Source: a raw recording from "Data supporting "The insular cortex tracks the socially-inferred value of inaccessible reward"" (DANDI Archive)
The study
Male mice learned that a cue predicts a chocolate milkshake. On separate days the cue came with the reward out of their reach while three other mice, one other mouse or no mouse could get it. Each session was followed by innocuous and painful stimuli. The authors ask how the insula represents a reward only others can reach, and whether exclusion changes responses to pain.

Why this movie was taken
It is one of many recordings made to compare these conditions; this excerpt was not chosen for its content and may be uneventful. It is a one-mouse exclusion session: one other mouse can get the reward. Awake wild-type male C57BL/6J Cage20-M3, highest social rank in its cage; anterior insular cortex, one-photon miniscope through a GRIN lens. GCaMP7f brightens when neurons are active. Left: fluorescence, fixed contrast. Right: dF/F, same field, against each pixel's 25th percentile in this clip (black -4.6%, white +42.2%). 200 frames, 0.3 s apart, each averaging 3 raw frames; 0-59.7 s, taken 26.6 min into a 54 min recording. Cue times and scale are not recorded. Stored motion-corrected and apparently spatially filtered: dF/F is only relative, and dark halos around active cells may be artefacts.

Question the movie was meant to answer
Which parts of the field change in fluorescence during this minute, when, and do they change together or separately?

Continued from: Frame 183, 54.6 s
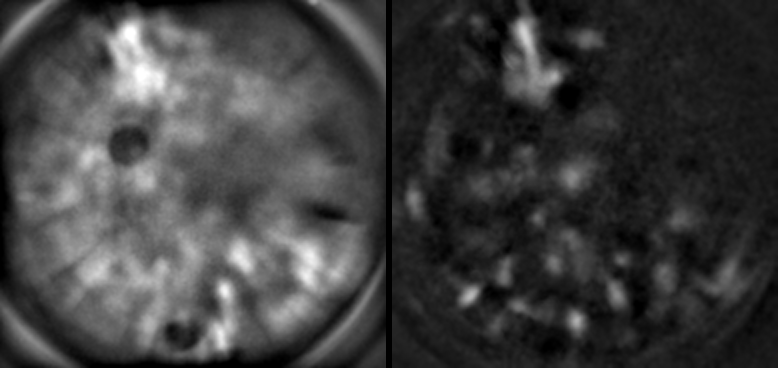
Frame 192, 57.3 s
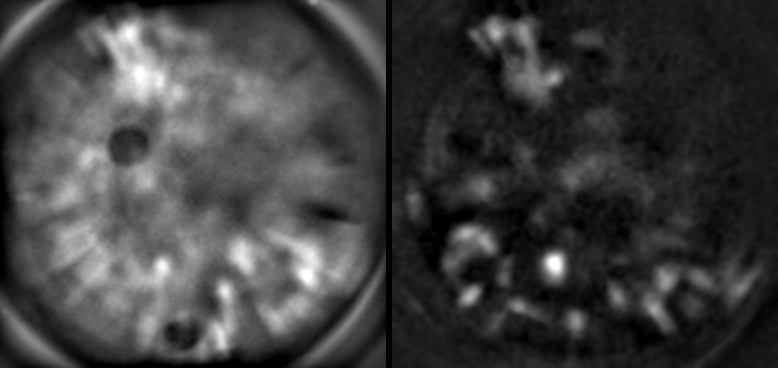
One lower-field neuron builds up activity until it dominates the field, and it is probably the same central lower cell that was recruited at about 30 s, now more strongly active. Its signal climbs steadily from 54.6 to 57.3 s and stands out in the raw fluorescence. Calcium accumulating over almost three seconds suggests repeated firing.

In the lower right, the round cell brightens to about 55.5 s and stays active, and its elongated neighbour joins by 56.4-56.7 s. These two sites also fired together at 27-29 s, so part of that local group is being recruited again, consistent with shared input or mutual excitation. The linear signals spreading toward the rim may include further, aberrated cells.

In the lower left, a faint patch at 55.5-55.8 s becomes a bright crescent by 56.4-57 s and extends around a dark centre, also brightening in the raw fluorescence. Several adjoining cells probably joined in turn, while the dark surround fits a filtering halo.

In the upper cluster, outer sources strengthen as the elongated cell fades. The dark patch beside the inner cell lifts as that cell dims. The previous central cell fades into a diffuse glow.

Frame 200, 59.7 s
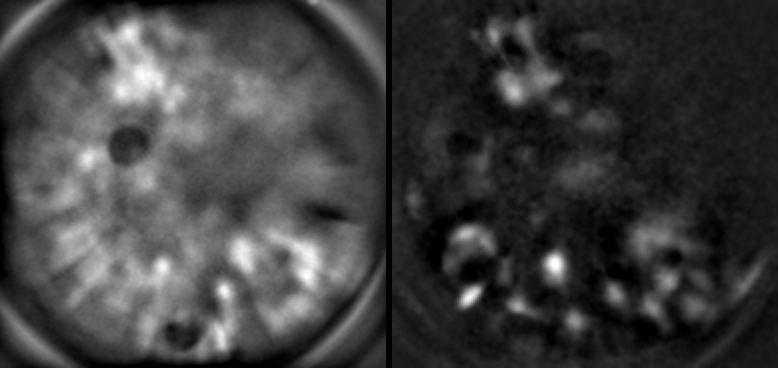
The network ends the minute as it began, with local groups of neurons recruited on separate schedules. In the lower left, the elongated neuron beside the crescent climbs quickly to saturation by 58.2 s, then dims slightly. The crescent changes little, so the two are probably separate cells, and the dark tissue between them may be a halo from both. The dominant neuron stays bright, which suggests continued firing.

In the upper cluster, a cell at the lower edge builds from about 58.2 to 59.4 s, and a small neighbour emerges by 58.8 s; shared input or local excitation could explain this overlap. The outer sources fade around a deepening dark patch, where a halo or movement may contribute. In the lower right, a broad glow grows from 58.2 to 59.7 s, probably neuropil or deeper cells, while nearby cells dim.

No field-wide burst appears in the minute's frames. Without cue times, this turnover cannot be linked to the unreachable reward.

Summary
Insular neurons take in calcium when they fire, and GCaMP7f reports this as brightening that outlasts the spikes. During this minute a changing minority of cells was active on a mostly quiet background. One neuron dominated from about 4 to 12 s. The broadest rise came at about 10 s, when patches in the upper cluster, centre and lower field brightened within a second, over roughly 5% of the field. A compact lower-field group was recruited from 27 s, and part of it again at 54-57 s. A source at the left dark body peaked at 37.5 s, and tissue above and below that body brightened at 41-42.6 s. Separated neurons overlapped at 44-46.5 s, when the active area reached about twice its earlier level, and the lower field was strongly active to the end. Rises lasting seconds suggest repeated firing. Fades do not show firing rate well: no measured event lost half its signal in less than about 2 s, and the same holds in this mouse's tone-only recording, so slow calcium clearance may contribute. Shared input or local excitation could explain grouped onsets, and inhibition may limit their spread. In-plane movement was too small to explain the main changes; halos, out-of-focus neuropil and a baseline raised by activity leave some dips uncertain.

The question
The movie answers this partly. Changes concentrate in the upper cluster, around the left dark body and in the lower field, while the upper-right sector stays near baseline. Neurons change mostly separately. Among 73 well-separated sites, at most seven came on within the same second, which is what independently shifted timings usually give. The rise near 10 s covers more tissue than the other overlaps, so some shared drive is possible there, but no field-wide burst occurs. Where and when are fairly clear. Cell identity, true synchrony and dips below baseline are not. Without cue times, nothing can be linked to the unreachable reward.

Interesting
1. Sites are reused: about 31 of 73 have at least two separate episodes. In the lower field, the round cell and its elongated neighbour fire together at 28 s and again at about 57 s, and the central lower cell that follows at 30 s returns to dominate at 57 s. Their signals co-vary more than under any time shift tried (correlations near 0.55), though I chose them after seeing the movie. The lower-left and elongated upper-cluster cells also overlap twice, but not clearly beyond chance. An ensemble is plausible. Extract cells over all 54 minutes and compare coactivity with time-shuffled data, cues and movement.

2. Diffuse glow surrounds compact sources at about 30, 43 and 51 s, but no consistent order holds: the glow leads by about one sample at 30 s, rises together with the core at 43 s and lags at 51 s. Elsewhere, in striatal cholinergic neurons, neuropil signal preceded somatic signal (PMC6338468); here a blurred soma could explain all three. Two-photon imaging with separate soma-targeted and axonal sensors would test the order.

3. The inner part of the left dark body brightens from 33 s, peaks at 37.5 s, briefly brightens again near 44 s and returns to its dark level only by the end. Its outer wall stays in place and the raw gain rivals that of the brightest neurons, so a cell beside or over a possible vessel probably fired, rather than the vessel changing calibre. I am sure of the brightening, moderately sure of its cause. A calcium-independent reference channel with a vessel dye would settle it.

